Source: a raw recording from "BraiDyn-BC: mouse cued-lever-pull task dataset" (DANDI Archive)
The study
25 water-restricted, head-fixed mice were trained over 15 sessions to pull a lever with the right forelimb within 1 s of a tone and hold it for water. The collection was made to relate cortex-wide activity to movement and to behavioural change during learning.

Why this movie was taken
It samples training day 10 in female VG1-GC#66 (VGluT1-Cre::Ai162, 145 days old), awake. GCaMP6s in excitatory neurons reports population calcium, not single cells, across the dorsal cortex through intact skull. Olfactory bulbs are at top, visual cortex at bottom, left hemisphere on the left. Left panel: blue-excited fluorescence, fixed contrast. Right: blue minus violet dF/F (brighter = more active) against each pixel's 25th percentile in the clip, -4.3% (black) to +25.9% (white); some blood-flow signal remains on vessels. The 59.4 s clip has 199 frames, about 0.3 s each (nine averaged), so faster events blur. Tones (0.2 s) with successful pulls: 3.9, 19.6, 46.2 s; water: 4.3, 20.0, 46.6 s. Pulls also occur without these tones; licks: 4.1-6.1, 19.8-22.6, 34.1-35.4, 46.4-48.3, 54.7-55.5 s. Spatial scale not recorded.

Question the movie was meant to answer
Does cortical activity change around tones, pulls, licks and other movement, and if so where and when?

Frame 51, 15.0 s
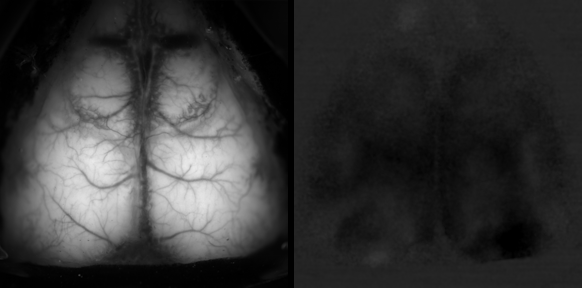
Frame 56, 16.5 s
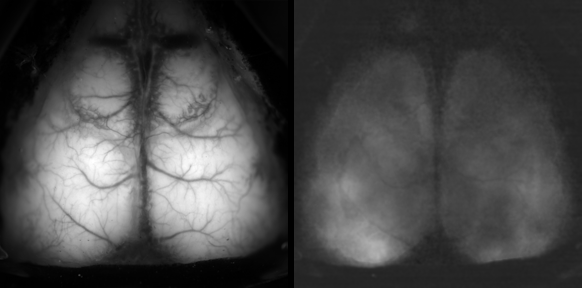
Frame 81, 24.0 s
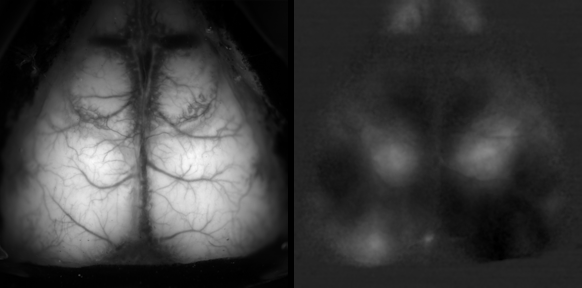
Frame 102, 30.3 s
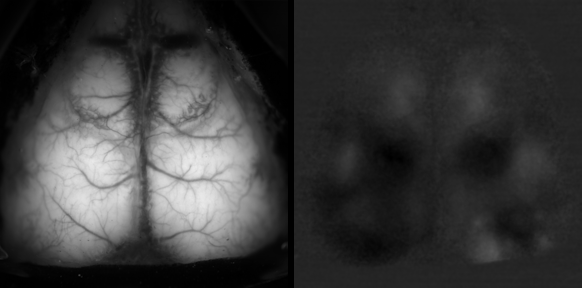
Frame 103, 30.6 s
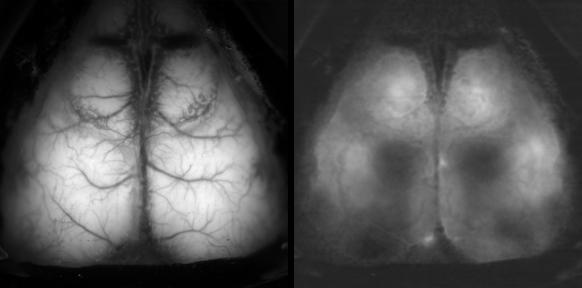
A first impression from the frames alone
Visual cortex falls into a deep trough about 1.4-2.1 s after the last lick in four of five pull-and-lick bouts. Seen: visual cortex becomes one of the lowest regions near 8.1-8.4 s (both sides, licks end 6.1 s), 24.0 s (right, licks end 22.6 s), 37.2-37.5 s (right deepest, licks end 35.4 s) and 57.3-57.6 s (both sides, licks end 55.5 s). Limb areas stay at or near reference, or still raised, in the same frames, so this is not simply global decay. The third reward is the exception: visual cortex was strongly active at 47.4 s and shows no comparable trough by 50.7 s. Inference: release from a movement or arousal state may suppress visual firing; a delayed blood-volume rise left by imperfect correction is a serious alternative. The notes treat these troughs separately and do not link them to bout offset.

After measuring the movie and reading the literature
Visual cortex dips after licking, but not specifically
In one mouse, signal over the right visual cortex fell to a brief low about two seconds after each of five licking bouts, but similar lows occurred at other quiet moments and in a session without licking, and in three other mice they were not reliably tied to licking.

Tests that would decide this could not be run: a lick-offset average over whole sessions, measured violet, pupil size and spiking. The replication that could be run came out against it: 0 of 3 other task mice show significant locking of visual cortex to lick offset, though two have only three or four lick bouts.

In this clip the dips are in the pixels. The right visual area falls below reference after 5 of 5 lick bouts, 1.4 to 2.1 s after the last lick, and the left after 4 of 5. The first reader's exception is an error: after the third reward the right side reaches -6.2% in blue at 50.1 s. Motion and duplicated frames are excluded. Locking to lick offset survives a correction for scanning windows (p=0.010) and shifts of the measured region.

It is not shown to be specific. Only 4 of 12 deep visual troughs in the clip follow a lick end, while 10 of 12 come shortly before a pull. Frontal cortex dips too, and visual-minus-limb does not stand out. Limb cortex stays raised in 2 of 5 bouts. Undershoot after lick and non-lick peaks does not differ (p=0.27).

My reading is that visual cortex follows movement and is low at quiet moments: the two correlate in 6 of 6 movies, and movement is below the clip median at deep troughs in 6 of 6. These are 2 s bins and a correlation, so cause is untested. A stronger version, that any activation is followed by an undershoot, failed: 28 of 48 non-lick and 8 of 25 lick episodes reach the lowest tenth, against 28-50% by chance.

Blood volume does not explain most troughs, since doubling the reconstructed violet leaves right-side values near -6 and -4 at 8.1 and 37.5 s. It could explain 50.1 s and contribute at 57.6 s.

Processing matters. Zero is each pixel's 25th percentile, so negative values are expected in about a quarter of frames and do not prove suppression. Black clipping hides the depth at 8.1 s. The dips are in blue alone, so subtraction did not make them. One 59 s excerpt with five bouts could align by chance.

The source paper says visual cortex follows pupil size around the pull and, in what I read, describes no lick-offset dip. The nearest opened paper shows V1 depolarising then hyperpolarising with running. What is left as new is a possible lick-offset locking in one mouse.

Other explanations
1. Lick- or bout-offset suppression of visual cortex. For: VR 5 of 5, scan-corrected p=0.010, stable to ROI shifts. Against: 0 of 3 other mice; lick versus non-lick undershoot in this clip not different (medians -3.2 and -2.1, p=0.27, non-independent values pooled); frontal cortex dips too. About 0.12.
2. Pre-movement low: troughs just before the next pull. For: 10 of 12 in the main movie, p=0.015; #78 5 of 7, p=0.06. Against: p=0.34-0.59 in the other four; pulls are frequent. About 0.1.
3. Blood-volume residue. For: implied violet lags blue by about 0.9 s; at 50.1 s it is -2.7/-3.3 and doubling its weight lifts VR from -6.2 to +0.3; tripling nearly cancels 57.6 s. Against: with weight 2, VR stays at -6.4 (8.1 s), -3.9 (37.5 s), -5.9 (15.3 s), -5.1 (28.5 s), and violet is near zero at 8.1 and 37.5 s. Main cause of most troughs about 0.08; contributor at 50.1 s likely. Violet was reconstructed by difference from 8-bit panels, interpolated in clipped frames.
4. Chance alignment in one 59 s clip, five bouts, window seen before testing: about 0.1.
Motion and frame faults: excluded.

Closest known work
Nearest opened: PMC5883328 (Shimaoka 2018, passages): V1 voltage signal depolarises then hyperpolarises with locomotion in mice. Same: biphasic V1 change around a movement bout. Differs: aligned to running onset, longer times, voltage. What is left as new is only a possible locking to lick offset, in one clip.
PMC12307678 (source, opened): VISp follows pupil around the pull; no offset dip described.
PMC9671502 (passages opened): wide-field imaging of self-initiated lever pulls, focused on pre-pull activity; no post-lick visual dip in the passages read.
PMC10089924 (search opening only): visual-cortex astrocytes signal when arousal-driven neuronal activity falls.
PMC6510533 (search opening only): ongoing activity is less bilateral in monocular V1, which may bear on the right-only dip at 24.0 s.

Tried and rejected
Third reward as exception: rejected, trough at 50.1 s. Pure hemodynamic cause: rejected for most troughs, not for 50.1 s. Global decay only: rejected at 24.0 and 57.6 s, not at 50.4 s. My own claim that any activation is followed by an undershoot: withdrawn after the count (28 of 48 non-lick, 8 of 25 lick episodes). Pull end without licks as trigger: p=0.055 both sides, 0.20 VR. Rest-movie undershoots of -7 to -9% are blue-only; some troughs in one rest movie coincide with violet of -2.6 to -3.6%, so they are not used as evidence of depth.
Not runnable here: lick-offset average over whole sessions, measured violet, pupil, spiking. Averaging and excerpting: nine-frame averaging blurs timing to 0.3 s but does not create a 0.6-0.9 s dip also present in blue alone; the 25th-percentile reference creates negative values; black clipping hides depth; taking one 59 s excerpt could produce the alignment by chance.

